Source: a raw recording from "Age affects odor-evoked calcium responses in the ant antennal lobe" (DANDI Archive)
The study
The authors image calcium in the antennal lobe of living clonal raider ants (Ooceraea biroi) given general odorants, alarm pheromones or paraffin oil solvent, at 3% or 48%, to ask whether odour coding differs between two-week-old, nurse-like ants and two-month-old, forager-like ants.

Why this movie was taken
It is one recording of that collection, not chosen for what it shows. A 15-day-old worker (clonal line B; ie1-DsRed, ObirOrco-QF2, 15xQUAS-GCaMP6s) is given 3% 4-methyl-3-heptanone, an alarm pheromone, triggered from 2.4 to 7.4 s. Two-photon GCaMP6s reports calcium in Orco-positive olfactory sensory axons in the glomeruli of the right antennal lobe (up lateral, right anterior, though the picture may be rotated or mirrored). Top row: mean of 4 planes 25-70 µm deep; bottom row: 85-130 µm. Left: fluorescence, with separate contrast for each row. Right: dF/F against the first 3 volumes (dark grey no change, brighter a rise, black a fall). 40 volumes, 1.21 s apart, 0 to 47.18 s; 0.385 µm per pixel. Only 8 of 33 planes are used, so some glomeruli are missed. Planes are aligned in x and y only: depth shifts can cause flicker or mottling, and bleaching can cause slow dimming.

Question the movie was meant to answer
Does calcium in the glomeruli change around the pheromone stimulus, and if so where, when and for how long?

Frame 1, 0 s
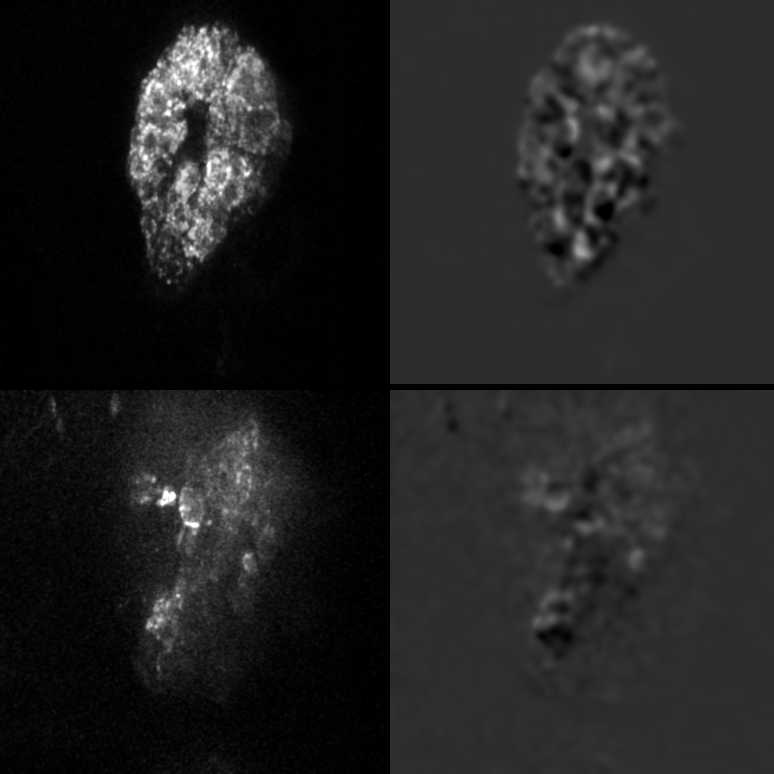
The antennal lobe, the ant's first odour-processing centre, is at rest, about 2.4 s before the pheromone. The axon terminals of its Orco-positive sensory neurons are filled with GCaMP6s, whose resting signal outlines packed, rounded glomeruli in the shallower planes. They surround a dark core that probably holds unlabelled neurites, such as those of projection neurons and local interneurons. Deeper, only scattered clusters of terminals and a few intense spots stand out, partly because tissue scatters light.

In insects generally, neurons sharing an odorant receptor converge on the same glomerulus. An odorant opens the receptor-Orco cation channels in the antenna, spikes travel down the axons, and calcium enters the terminals and triggers transmitter release. Which glomeruli brighten thus reports which receptor types were activated, though GCaMP6s smooths the timing. Earlier work in this ant found that alarm pheromones activate only a few glomeruli, so 4-methyl-3-heptanone may evoke a sparse response here.

No glomerulus is clearly active yet. The dF/F map mixes small bright and black patches side by side, strongest toward the narrow end of the lobe, as slight tissue movement would produce, although minor spontaneous activity cannot be excluded. This frame also belongs to the baseline, so its mottling sets the level a real response must exceed.

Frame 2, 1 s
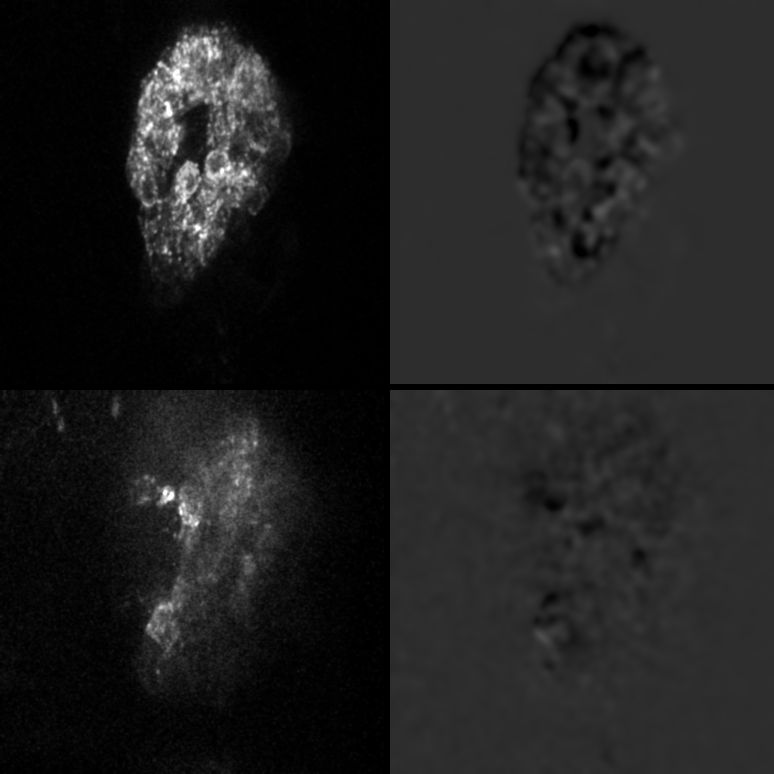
The sensory axons are still at rest, about 1.2 s before the pheromone, and no glomerulus shows a convincing calcium rise. What changed is probably the slice of lobe being sampled. Beside the dark core, two rounded glomeruli now stand out with bright rims and dimmer centres, and the deep cluster toward the narrow end has taken on a similar outline, while terminals at the narrow tip have faded. New outlines in both depth ranges fit a small movement of the living brain in depth better than firing, which should brighten a glomerulus without reshaping it.

The bright rims suggest that Orco axon terminals are denser at the edge of these glomeruli, as in the honeybee, where sensory axons mainly fill the outer layer.

Several dF/F patches have reversed, including the brightest one near the narrow end, now black. Because this volume is also in the baseline, such opposite swings are expected and do not indicate inhibition.

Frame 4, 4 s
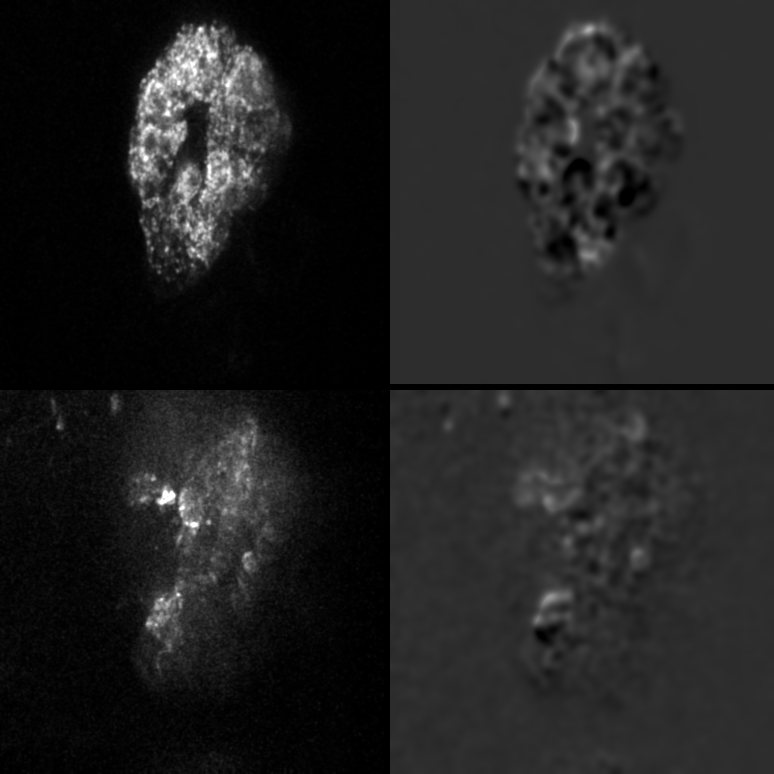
The lobe probably shifted in depth again, abruptly, about 1.2 s after the pheromone was triggered, and no glomerulus yet shows a clear calcium response. The axon terminals had kept the same pattern until the trigger. Now the two rimmed glomeruli beside the dark core have lost their sharp outlines, leaving a black crescent in dF/F, while the core looks longer and narrower; the lobe looks much as it did at 0 s. The deep cluster toward the narrow end pairs a bright arc with a black patch, as displaced tissue would. A startle-like movement of the ant is possible, but the frames cannot show its cause.

The dF/F swings are stronger partly because this is the first volume outside the baseline.

A weak response could be hidden here, since odour delivery and GCaMP6s both add delay. In the volume that began with the trigger, deep terminals beside the cluster brightened diffusely by roughly 15%, but that volume is in the baseline and the rise vanished with this shift. Deep terminals around the intense spot and a small round glomerulus across the lobe are also brighter now; both were bright at 0 s too, and small structures outside the lobe changed, which favours movement. A real response should persist within a stable outline.

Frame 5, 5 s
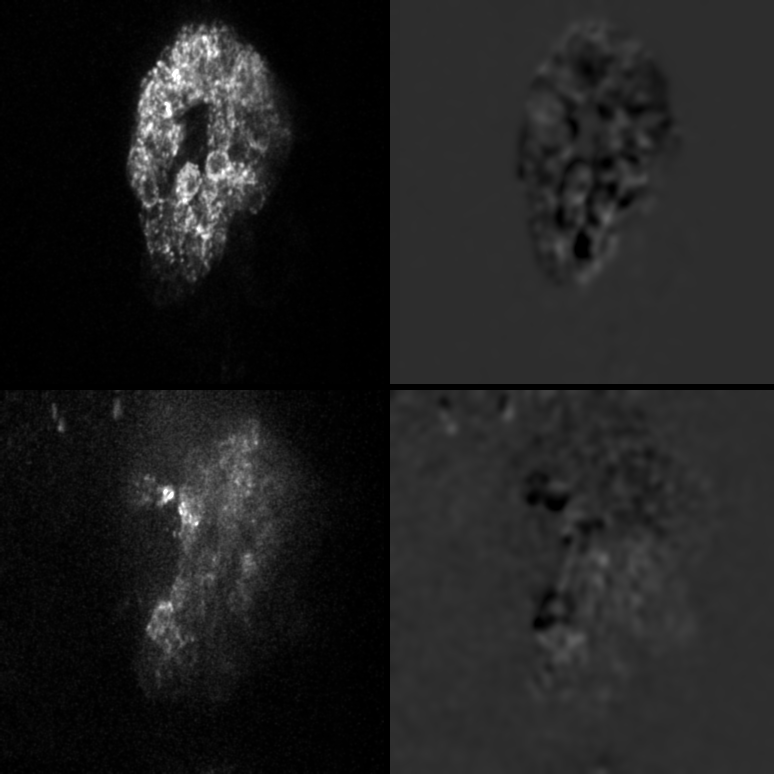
The lobe seems to have swung back in depth, and about 2.4 s into the pheromone pulse the sensory axons still show no convincing calcium response, although one may be starting. The two rimmed glomeruli beside the dark core have regained the outlines they had before the trigger, which supports the earlier reading that tissue movement, not a change in firing, had blurred them.

Both candidates from 4 s fail the persistence test: the deep terminals around the intense spot are now mostly black in dF/F, and the small round glomerulus has lost its distinct rise. GCaMP6s decays too slowly for a real response to flip below baseline so easily within 1.2 s.

Deep terminals beside the cluster, toward the narrow end, have brightened to about 17% above baseline. They were nearly as bright at 2.4 s in a lobe with similar outlines, so this could be an early pheromone response that the shift at 4 s interrupted, or the edge of the displaced cluster, which is black alongside. A fainter, diffuse rise also reaches deep terminals between the cluster and the small glomerulus. It fills no glomerular outline and accompanies dimming toward the broad end, so a tilt or depth shift could produce it, though weak activation remains possible.

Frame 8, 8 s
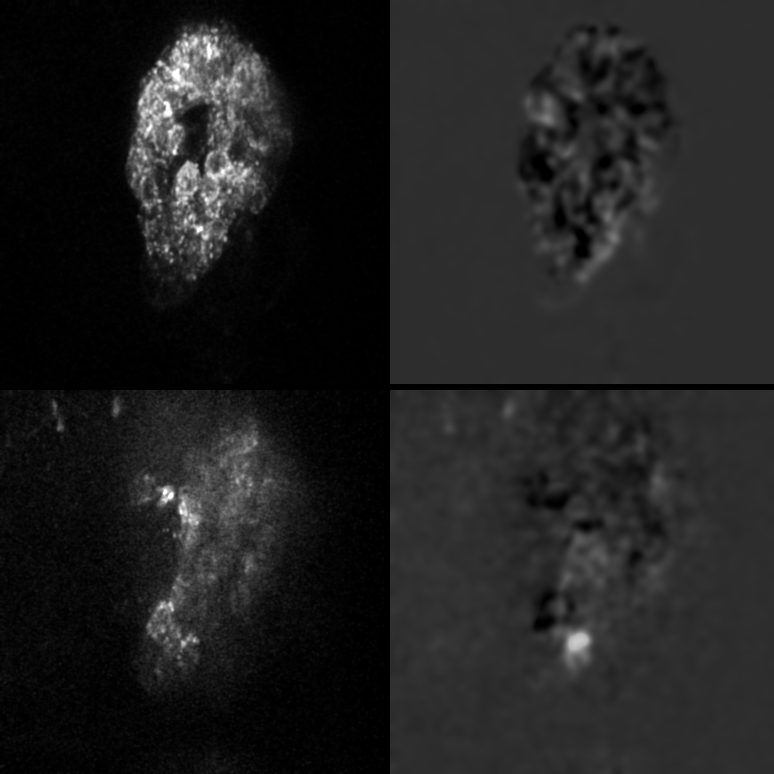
One small group of deep sensory terminals, beside the cluster near the narrow end of the lobe, now gives the first convincing calcium response. Its GCaMP6s signal became distinct by about 6 s, during the pulse, and climbed in the same place at each step, from roughly 40% above baseline at 6 s to nearly 80% now, about 1 s after the trigger ended. The group, about 10 µm across, also stands out as a new knot of bright terminals in raw fluorescence. The shallow outlines barely changed meanwhile, and the neighbouring dark patches did not deepen in step, so a shift in depth explains this steady rise poorly, though it may add to it.

Probably axons sharing one receptor type are responding to 4-methyl-3-heptanone, with lingering odour and the slow sensor carrying the rise past the trigger. A single strong hotspot fits the sparse coding expected.

Two weaker rounded rises appeared across the lobe by about 7 s. The one toward the broad end has held at roughly 20%, while the other has weakened; either may be a weak response, but both are small enough for movement to produce. The shallower patches still pair bright with black, so they are not clearly a response.

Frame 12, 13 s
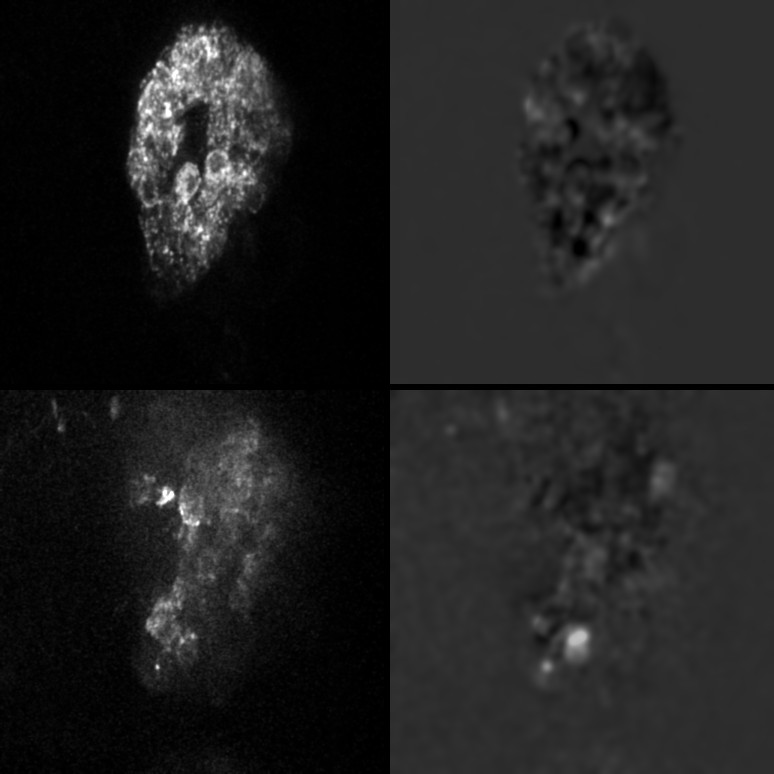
The small group of deep terminals beside the cluster near the narrow end is still strongly active about 6 s after the trigger ended. Its GCaMP6s signal has held close to its 8 s level, in the same place and shape. Meanwhile the lobe has apparently settled nearer its baseline depth: the dark patches around the intense spot have mostly faded and the shallow mottling has weakened. A displacement artefact should have faded with them, so this strengthens the case for a real response. GCaMP6s decay alone is unlikely to hold such a plateau, so lingering odour or continued firing of the sensory neurons probably keeps calcium entering the terminals.

Across the lobe, the rounded rise toward the broad end has become slightly more distinct, at about a quarter above baseline, and it too has lasted while the mottling weakened; it may be a weak, later response. Its neighbour, nearer the narrow end, has faded. A tiny spot beyond the cluster has also brightened since about 11 s, but the cluster is changing outline there, so depth movement remains likely.

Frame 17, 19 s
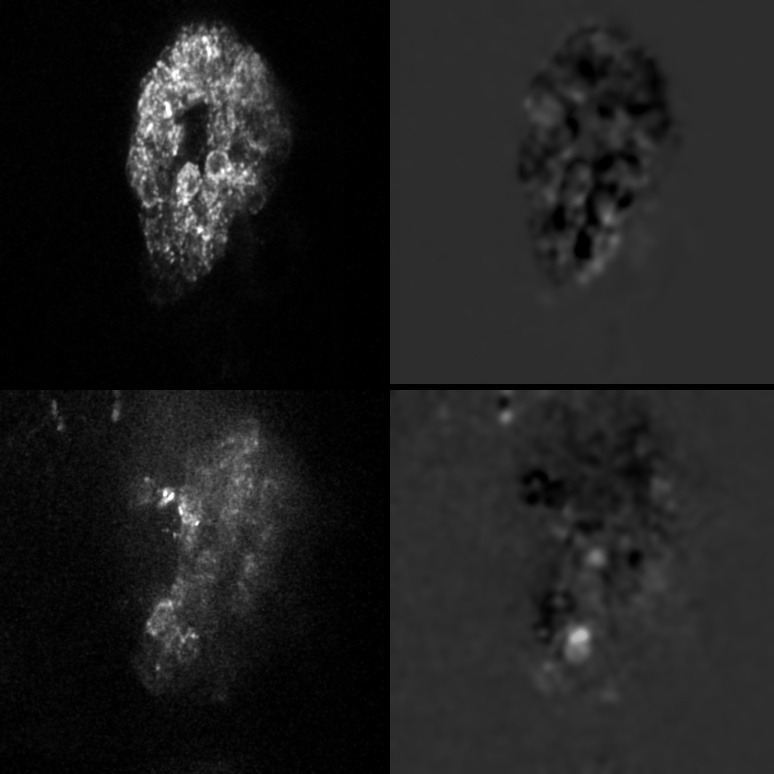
The small group of deep sensory terminals beside the cluster is still active about 12 s after the trigger ended, though its signal has begun to weaken, mostly in the fainter part toward the narrow end. It kept its place through a new tissue shift at about 17 s, when dark patches returned over the intense spot and cluster; shallow mottling then strengthened. That makes a pure depth artefact less likely, although the shift may contribute to the dimming. GCaMP6s usually decays within a few seconds, so calcium probably keeps entering these axons, through lingering pheromone or continued firing; slow calcium clearance could add to this.

The weak rise across the lobe held until about 16 s, then faded as the tissue shifted, so it may have ended or left the sampled planes. The tiny spot beyond the cluster faded too, supporting the movement reading. A small mid-lobe spot, distinct since 17 s, appeared with the shift, so late activation there is unproven.

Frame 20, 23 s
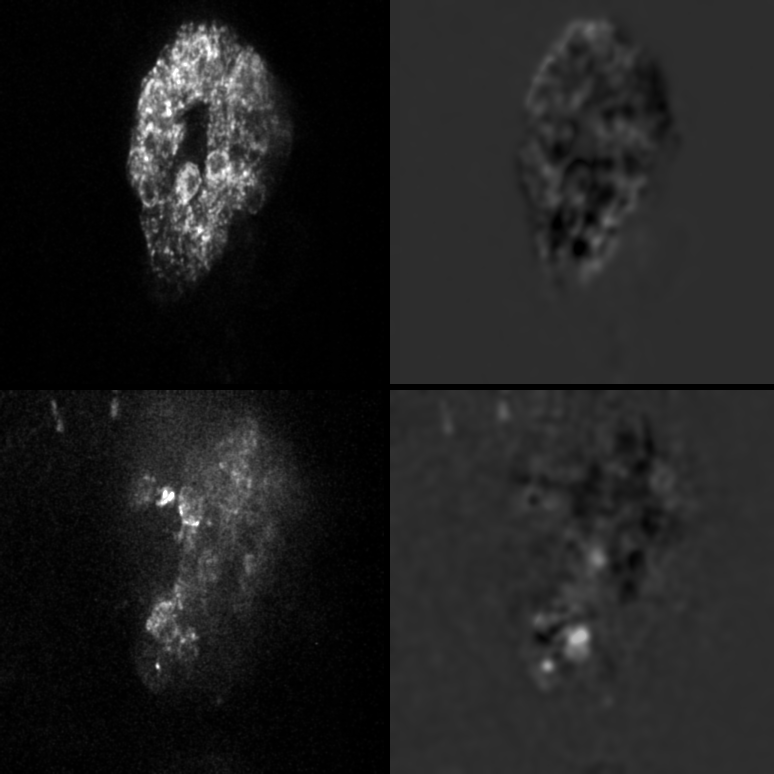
The small group of deep sensory terminals beside the cluster still holds raised calcium about 16 s after the trigger ended. Its GCaMP6s signal slipped slightly until 22 s, then recovered to about its 19 s level just as the lobe shifted in depth: the cluster turned from mostly black to mixed bright and black in dF/F and changed outline, and dark patches around the intense spot had largely gone. The weakening noted at 19 s was therefore probably partly a sampling effect, not simply calcium clearance. Persistence through repeated shifts still favours a prolonged response, probably sustained by residual pheromone or continued firing, though a lasting offset from the baseline depth could add to it.

The mid-lobe spot kept its place and its brightness, nearly 40% above baseline, through this shift, so weak late activation is more plausible than before, though unproven. The tiny spot beyond the cluster returned abruptly as a raw-fluorescence point while the cluster changed outline, more like a bright structure re-entering the planes than firing.

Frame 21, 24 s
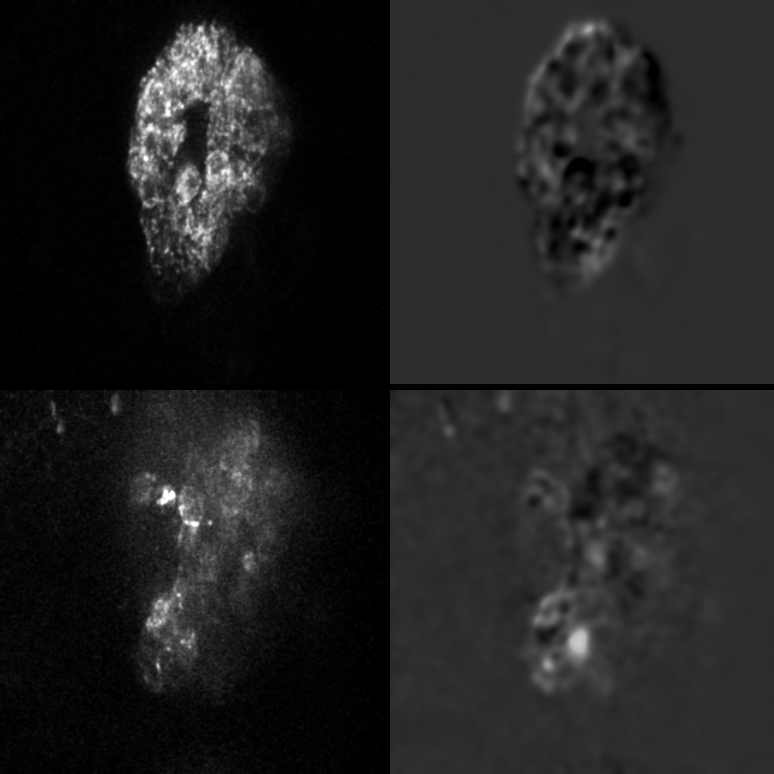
The lobe appears to be drifting in depth again, while the small group of deep sensory terminals beside the cluster still holds raised calcium about 17 s after the trigger ended. The shallow rimmed glomeruli are losing their crisp outlines, though their rims are still visible, and a black crescent has returned beside the core, much as at 4 s. Deep down, thin bright arcs now trace the cluster and the glomerulus by the intense spot, and the streaks outside the lobe changed too, so displacement explains these better than new firing.

The active group stays in place and about as bright, near 80% above baseline, but its tilted, two-part shape has become one upright oval. At 4 s, with shallow outlines much like these, it showed no rise, so the signal cannot be only a matter of which depth is sampled. The planes probably now cut a different part of the same terminals, so small changes in level here say little about whether the response is growing or decaying.

The mid-lobe spot persists but is broader and slightly dimmer, so weak activation there remains unproven. The tiny spot beyond the cluster held its brightness while new outlines formed around it, again favouring a bright structure brought into the planes.

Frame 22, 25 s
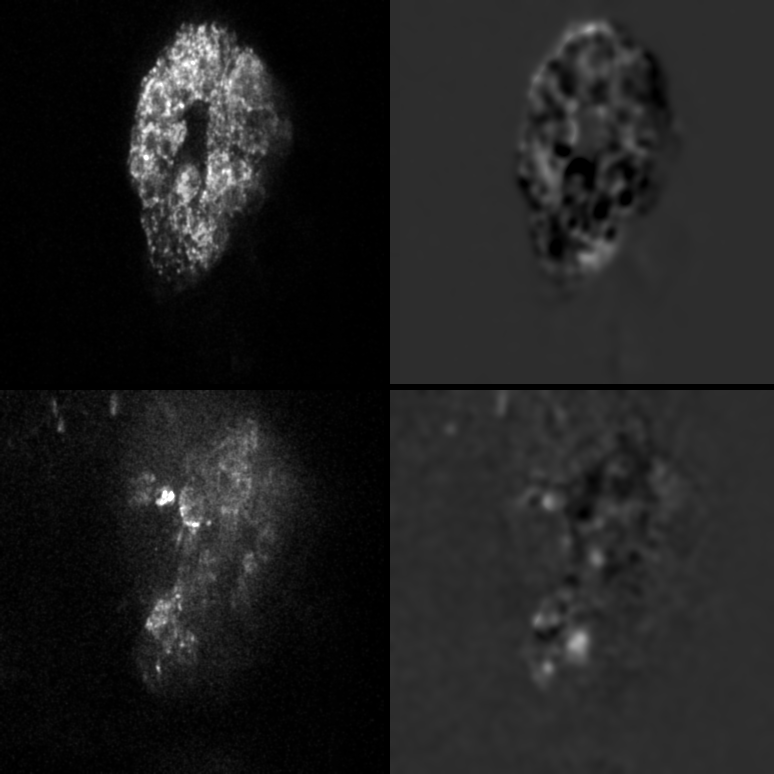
The small group of deep sensory terminals beside the cluster still holds raised calcium about 18 s after the trigger ended, though its GCaMP6s signal has dropped visibly within one volume, from about 80% to under 60% above baseline. The upright oval of 24 s has become dimmer and tilted again, with a fainter part toward the narrow end, while the thin arcs around the cluster have largely broken up. The lobe's overall outlines changed only modestly in this step, so calcium may be falling as the pheromone clears or the sensory neurons adapt; continued tissue movement could also contribute, and one step cannot separate them.

The shallow glomeruli beside the core blurred further as the drift in depth continued. A new bright patch at the edge of the intense spot is probably displacement of a very bright structure, not late firing.

The mid-lobe spot is compact again and still in place. Weak late activation there remains possible, but its changing shape follows the tissue shifts.

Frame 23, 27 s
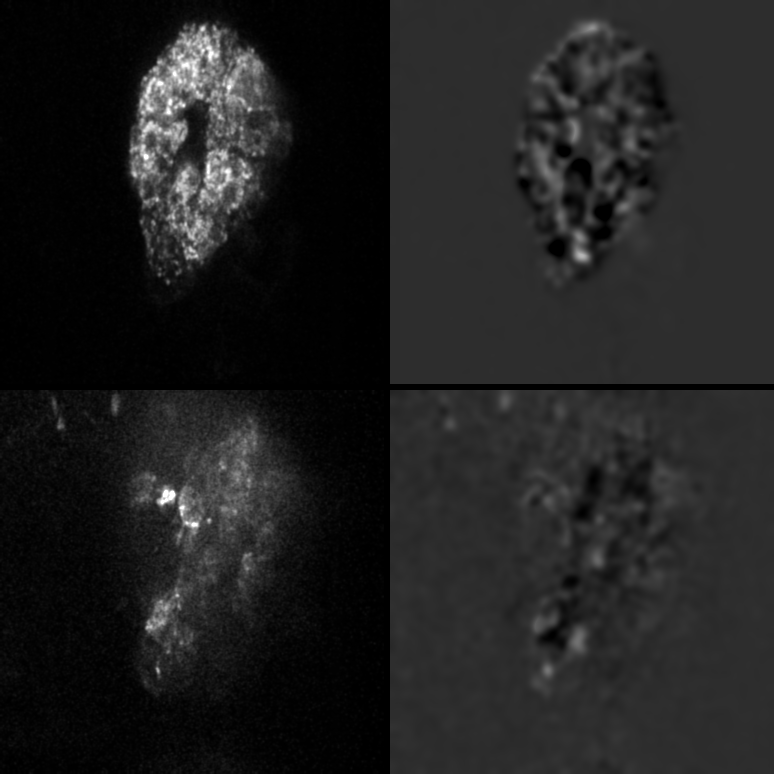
The small group of deep sensory terminals beside the cluster still shows raised calcium about 19 s after the trigger ended, but its GCaMP6s signal has fallen for a second successive volume and is now a narrower, much weaker patch, at roughly 30% above baseline after about 80% at 24 s. Falling calcium as the pheromone response wanes would fit. Yet the lobe moved again: the cluster's black patch enlarged beside the active group, so sampling probably contributes.

In the shallower planes, a broad bright patch near the narrow end has shrunk to a compact one lying almost directly over the active group. The same patch lay there at 0 s, before any odour, and the lobe's outlines now resemble that volume closely, so it is a structure brought back into these planes, not the response spreading upward. The deep group itself showed no rise at 0 s, so what remains there is still probably calcium.

The bright patch at the intense spot vanished within one volume, supporting displacement. The mid-lobe spot weakened too, leaving late activation there unproven.

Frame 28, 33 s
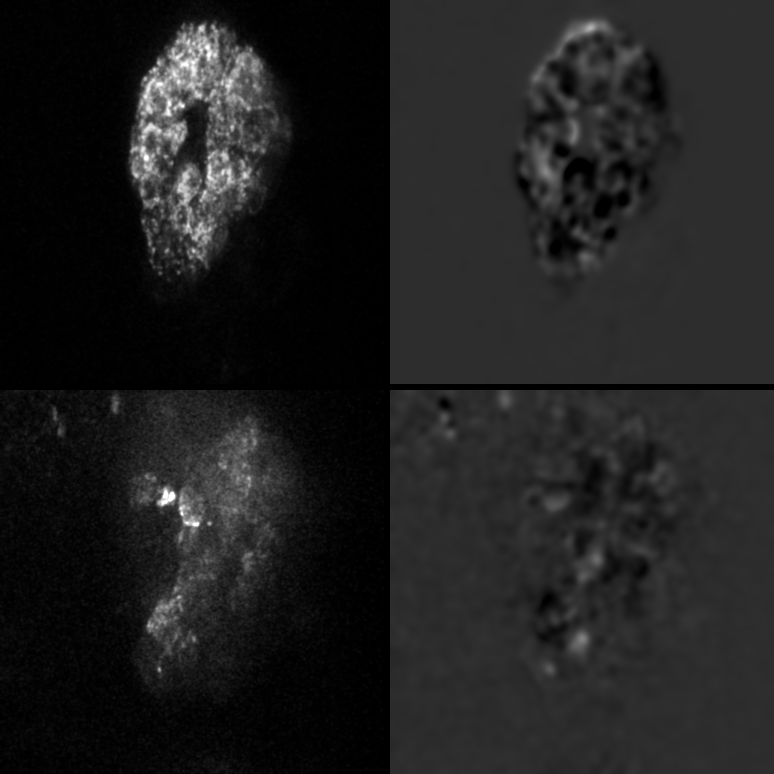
The small group of deep sensory terminals beside the cluster still holds raised calcium about 25 s after the trigger ended, in the same place, now as a compact patch. After its steep fall between 24 and 27 s, its GCaMP6s signal has only fluctuated, at roughly 25-35% above baseline, well under half of its earlier plateau. The shallow outlines since 28 s closely match those at 24 s, when the group was still strong, so most of that fall was probably a real loss of calcium as input from the axons waned, with depth shifts adding flicker. The persistence of a weaker signal suggests residual pheromone, continued firing or slow clearance, though a lasting depth offset may inflate it.

The shallow patch over this group collapsed in one volume as a rimmed glomerulus beside the core regained its outline, as displacement would produce.

The mid-lobe spot recovered but has become elongated. Another shift accompanies this frame: structures outside the lobe now pair black with bright, and a bright patch has returned beside the intense spot. Late activation mid-lobe remains unproven. Elsewhere the shallow dark patches largely kept their places after 28 s, as a sustained depth offset would produce; they are not evidence of inhibition.

